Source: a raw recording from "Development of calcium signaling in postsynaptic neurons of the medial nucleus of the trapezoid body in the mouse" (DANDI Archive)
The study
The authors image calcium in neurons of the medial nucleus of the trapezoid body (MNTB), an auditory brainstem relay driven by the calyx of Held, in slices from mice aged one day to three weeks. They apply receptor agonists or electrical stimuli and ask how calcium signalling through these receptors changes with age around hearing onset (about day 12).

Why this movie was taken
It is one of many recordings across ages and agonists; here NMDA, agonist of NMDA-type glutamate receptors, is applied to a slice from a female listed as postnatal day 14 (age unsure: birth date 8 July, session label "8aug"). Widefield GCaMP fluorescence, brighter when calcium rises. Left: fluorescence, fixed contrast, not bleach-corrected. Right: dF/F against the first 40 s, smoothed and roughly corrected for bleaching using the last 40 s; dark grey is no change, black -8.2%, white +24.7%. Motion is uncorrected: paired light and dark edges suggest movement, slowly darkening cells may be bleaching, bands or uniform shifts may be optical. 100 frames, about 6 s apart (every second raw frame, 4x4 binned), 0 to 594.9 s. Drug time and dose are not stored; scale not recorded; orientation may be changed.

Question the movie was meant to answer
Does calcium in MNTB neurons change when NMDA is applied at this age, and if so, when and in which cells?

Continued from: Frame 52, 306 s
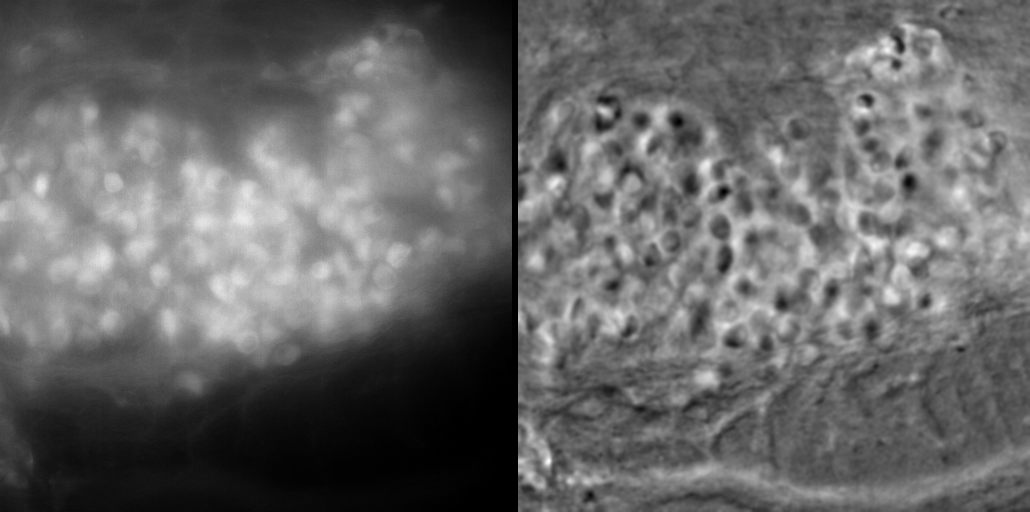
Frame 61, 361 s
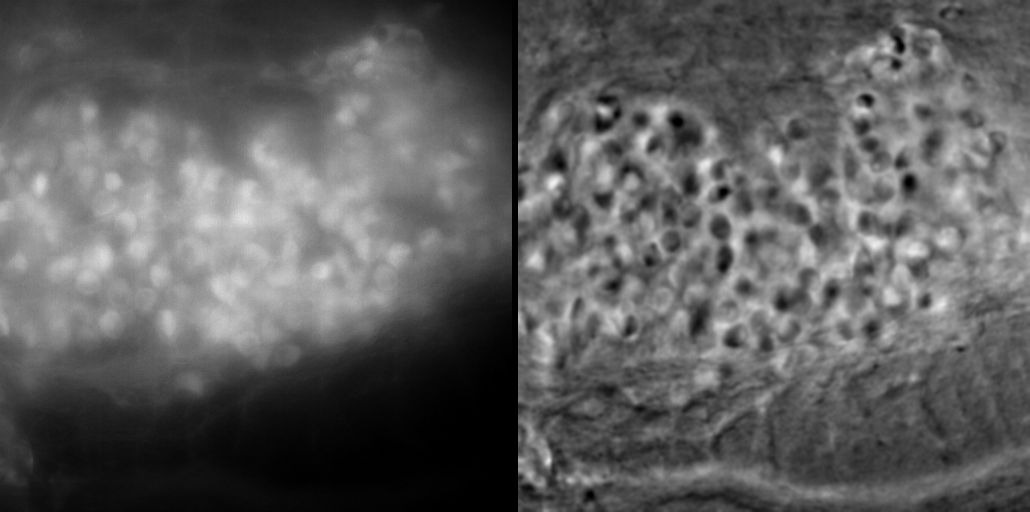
The MNTB's calcium response continues its uneven recovery, with no new wave of recruitment; the typical soma loses about 5% over these 55 s. The late responder at the fibre-side edge of the mid-band sinks steadily and reaches its pre-rise level by about 350 s, so its calcium rise was transient, lasting about a minute in all. The neuron just beyond the fibres dims steadily. Clearance probably exceeds entry in both. The late pair at the far end declines less and still stands out, perhaps because residual entry or slower extrusion keeps its calcium up.

The soma at the outer edge of the mid-band, beside the notch, which rose with the population, barely fades and so stands out more and more as its neighbours dim. Weak continuing entry is possible, but a small focus change could also hold it up. Near the fibre border at the far end, a light patch grows against one side of a compact dark soma without filling it, which points to movement.

The fibre region darkens mainly by 361 s, so the broad dimming then is probably optical. Dark somata deepen as the haze around them wanes, and nothing here distinguishes NMDA washout from receptor desensitization.

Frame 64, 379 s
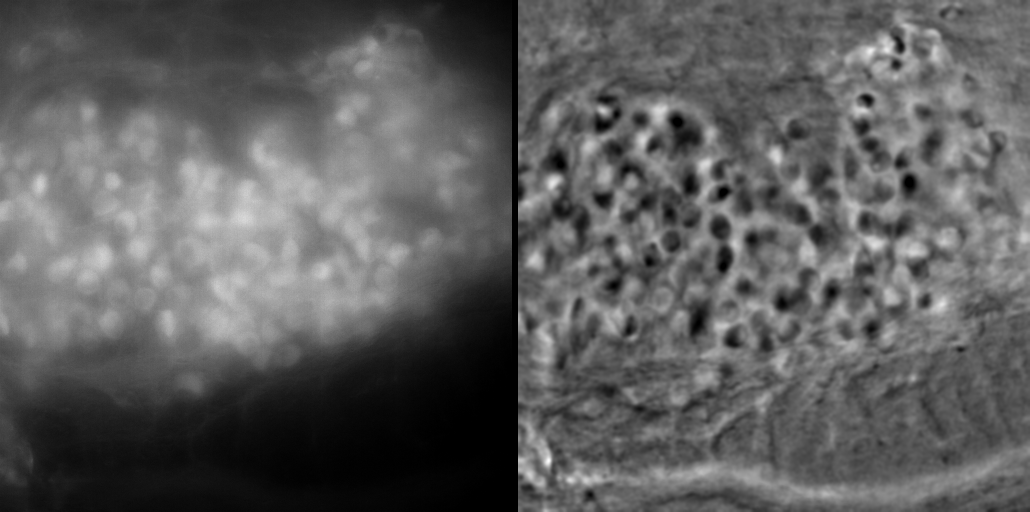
The MNTB neurons keep losing calcium signal, and no soma newly fills. Over these 18 s the typical soma dims by 3–4%, a loss as steep as any earlier in the recovery. The band dims at cell bodies and in the haze between them, while the tissue on its outer side holds steady or lightens a little, so a uniform loss of light cannot explain the change. Clearance therefore probably still exceeds entry, with bleaching, which is greatest where indicator is dense, and defocus adding to the fall. The neuron just beyond the fibres fades further and now barely stands out from its surroundings.

The soma beside the notch now dims with the rest but stays bright relative to its neighbours, which still doesn't separate weak calcium entry from a focus change. The late pair near the far-end fibre border also fades, but remains 12–14% above baseline, so recovery there is incomplete. The compact dark somata keep their outlines and deepen with the rest, which fits bleaching or drift better than a new fall in calcium.

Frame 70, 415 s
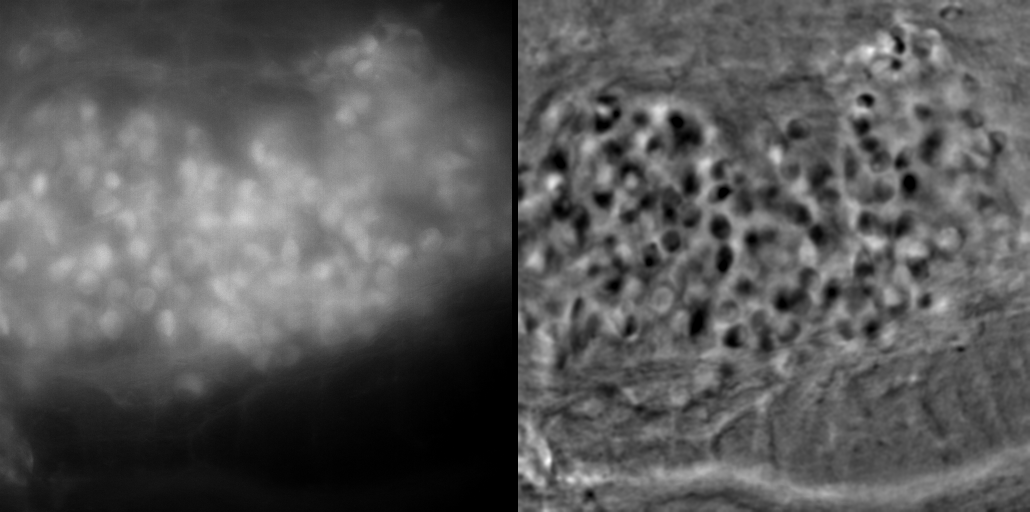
The MNTB neurons are still declining rather than steady: over these 36 s the typical soma loses nearly 4%, almost every cell takes part, and no soma newly fills. Even after the rough bleaching correction, the centre of the nucleus falls from about 5–6% to 4% above baseline. This is faster than the fading before the response began, so slow clearance of the remaining calcium is plausible, with bleaching and a continuing loss of focus contributing. The brief dimming at 385 s is strongest outside the band, includes the nearly unlabelled fibre region and is largely gone by 391 s, so it is probably optical.

The late pair near the far-end fibre border fades as well, from 12–14% to 10–11% above baseline, but is still brighter than its neighbours, so recovery there remains incomplete. The soma beside the notch dims least. The compact dark somata keep their outlines and deepen, as expected from accumulated drift and bleaching. This quiet decline cannot show whether NMDA has washed out or the receptors have desensitized.

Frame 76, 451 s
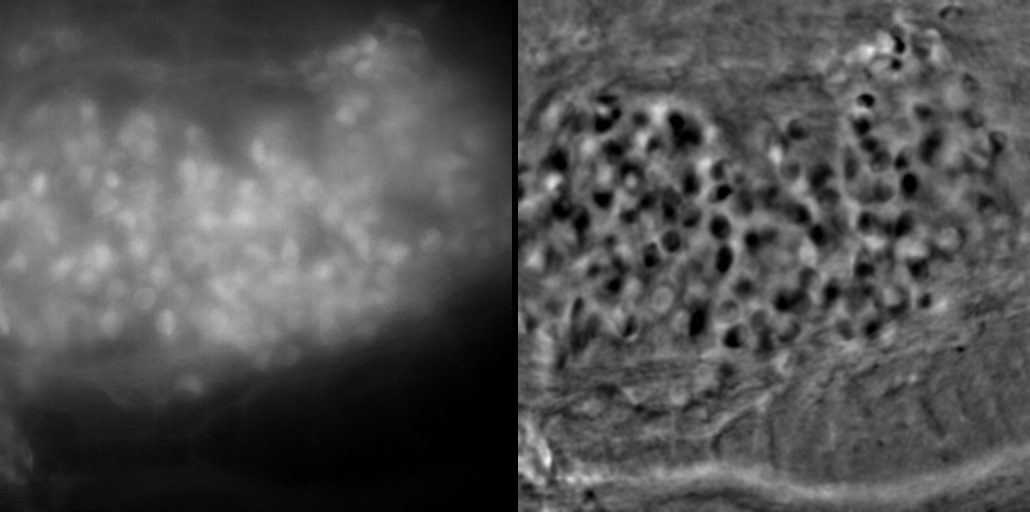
The MNTB neurons continue their slow, shared fade: over another 36 s the typical soma loses about 3%, and no soma fills. There is no second wave of NMDA-driven entry and no sign of the cells losing calcium control, which would probably appear as a sustained, growing rise. The corrected signal in the centre of the nucleus sinks from about 4% to just under 3% above baseline, so the last of the response may still be clearing, but bleaching and defocus run in the same direction. Brief spontaneous transients could still be missed at this sampling interval. The dip at 427 s also affects the nearly unlabelled fibre region and largely reverses by 433 s, so it is probably optical.

The late pair near the far-end fibre border falls from 10–11% to about 7–8% above baseline and is merging with its surroundings, so its calcium is now probably being cleared rather than held. Only the soma beside the notch keeps nearly its full corrected signal; steady residual entry or a focus offset could sustain it. Because the bleaching correction relies on the recording's end, a small sustained calcium elevation shared by all the cells could also be hidden.

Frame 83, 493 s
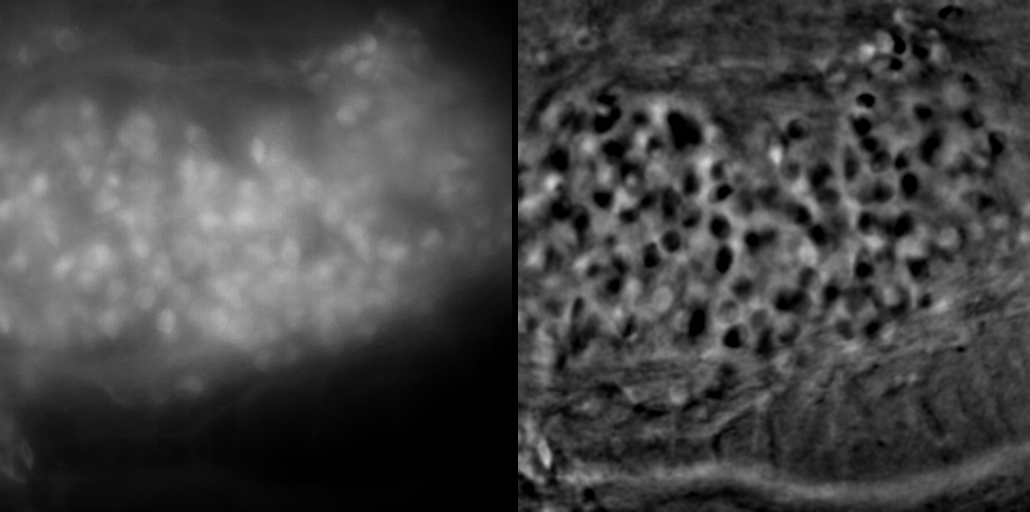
The MNTB neurons show no renewed wave of calcium entry and go on fading, by about 2–3% in the typical soma up to 487 s. At the near end of the nucleus, one or two somata, including the neuron that had filled first, drop by a further 1–2% around 456 s while the outlines around them hold. The end of a small calcium rise could explain this, but the change is too small to exclude focus or bleaching.

The soma beside the notch keeps its shape and corrected brightness. The late pair near the far-end fibre border loses a little more and no longer stands out as two bright somata. The compact dark somata keep their outlines, and more cells now look dark, which fits the continuing slice drift, softening of outlines and bleaching better than a fall below resting calcium.

At 493 s the field darkens in one step, most obviously in the sparsely labelled tissue outside the nucleus. This is probably optical, so the deeper dark somata at that moment do not show a fall in calcium.

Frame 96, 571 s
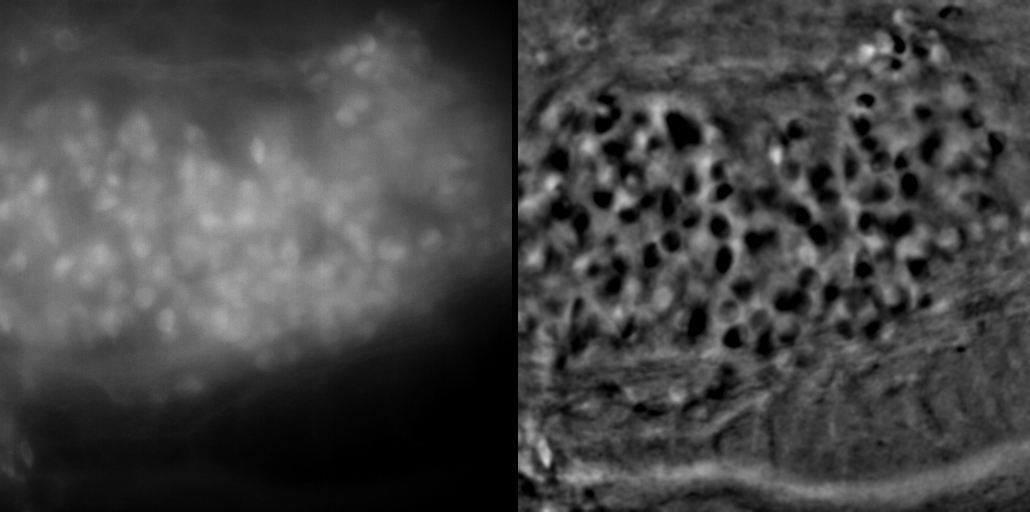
The MNTB population now fades only slowly, about 2% from 499 to 559 s, a rate close to that before the response, so whatever calcium NMDA had raised is probably largely cleared. Against this quiet background two neighbouring neurons near the fibre border at the near end fill briefly. One brightens abruptly by about 3% at 559 s and declines slowly afterwards. The other brightens by about 3% at 571 s. Both are whole somata in raw fluorescence, with level neighbours, so brief spontaneous calcium entry is likelier than movement. Single cells can therefore still raise their calcium. No wider wave follows, and no cell shows a growing calcium load that would suggest failing regulation.

The darkening at 493 s is gone by 499 s, supporting an optical cause. The dimming that starts around 565 s is different: it is strongest in the nucleus and slight over the sparsely labelled fibres, and it is shared by nearly all cells. A focus or illumination change is likelier than a synchronous fall in calcium.

The soma beside the notch stays bright. The late pair no longer differs clearly from its surroundings.

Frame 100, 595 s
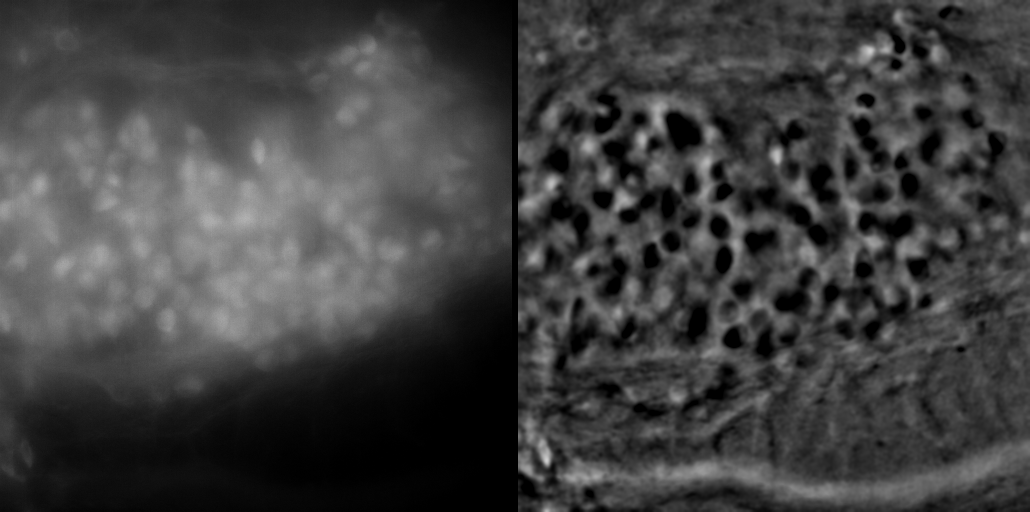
The MNTB neurons end the recording without any new wave of calcium entry. The neuron near the near-end fibre border that brightened at 571 s has dropped back by 577 s, so its rise was very brief, while its neighbour, active since 559 s, is still fading. The typical soma dims by another 2% over these 24 s, almost equally in all cells, including the one beside the notch. Such a uniform loss suggests light or focus more than calcium. The corrected signal is forced toward baseline here, so it cannot prove a full return to resting calcium.

Overall, the movie shows one staggered calcium rise, beginning around 168–174 s, passing through most of the nucleus between about 184 and 212 s, peaking at 222–228 s and then declining for several minutes. Its whole-soma filling and cell-by-cell timing fit NMDA receptors still able to drive calcium entry at this uncertain age, probably with help from voltage-gated channels. Without the drug time or a receptor blocker, NMDA remains the likely cause rather than a proven one. No soma can be named a non-responder, because scattered light, drift and bleaching hide small differences.

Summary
MNTB principal neurons are normally driven by the calyx of Held. Their NMDA receptors pass calcium when glutamate or NMDA binds and depolarization relieves magnesium block. Pumps, exchangers and stores then clear it. Until about 162 s there is no population rise, only slice drift and defocus, plus small spontaneous rises in single cells; one neuron at the near end brightens about every 30–36 s. From 168–174 s a soma outside the band and then scattered neurons fill. Recruitment starts at the near end and along the outer border and reaches the centre and the fibre border 10–20 s later. The typical soma gains about 15%, peaking at 222–228 s. The signal then falls, steeply at first; two cells near the far-end fibre border peak only at 246–252 s, and one more fills briefly at 288–294 s.

The fall continues past 415 s and slows after about 500 s, with no second wave. Bleaching, defocus and falling calcium cannot be fully separated in this late part. Two neurons near the near-end fibre border show brief rises at 559 and 571 s.

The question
Yes, very probably. Calcium rises in most of the MNTB: whole somata fill, raw fluorescence rises, and neighbouring cells differ in timing. The rise begins at 168–174 s, is at half its height near 201 s in the typical cell (184–212 s across nearly all), peaks at 222–228 s and is receding by 258 s. All 95 somata followed gained at least 5%, though scattered light from neighbours contributes, so neither responders nor non-responders can be counted exactly. Three other NMDA recordings in this dataset, at P7 and P14, begin to rise at about 160–170 s too, which supports a timed drug arrival; one at P21, with uncertain drug identity, shows no such rise. The drug time is missing and no blocker was used, so NMDA remains the likely cause. The uncertain age and few recordings prevent any conclusion about development.

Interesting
1. Recruitment sweeps from the near end and outer border toward the centre and fibre border, and neighbours rise and decay at different times. Drug access, receptor number, magnesium block or clearance could differ between cells. I am confident of the staggering, but not of its cause. Repeated applications with a co-perfused dye, low magnesium, and NMDA or calcium-channel blockers would help separate these.

2. One neuron pulses by 2–3% at about 6, 42, 72, 102 and 138 s, then is among the first to respond. I am confident of the pulses, less so that its activity explains its early response. An already active cell may have less magnesium block. Faster imaging with tetrodotoxin and glutamate blockers would test whether firing or synaptic input drives it. The single rises at 12, 559 and 571 s show that other neurons are also occasionally active.

3. Somata outside the main band respond, one at the very start and one beyond the fibres that is still bright at 258 s. They could be displaced MNTB neurons or another cell type. I am confident of the rises but unsure of identity. Post hoc staining for glycinergic and principal-cell markers, with patch recording under synaptic blockers, could test direct sensitivity.

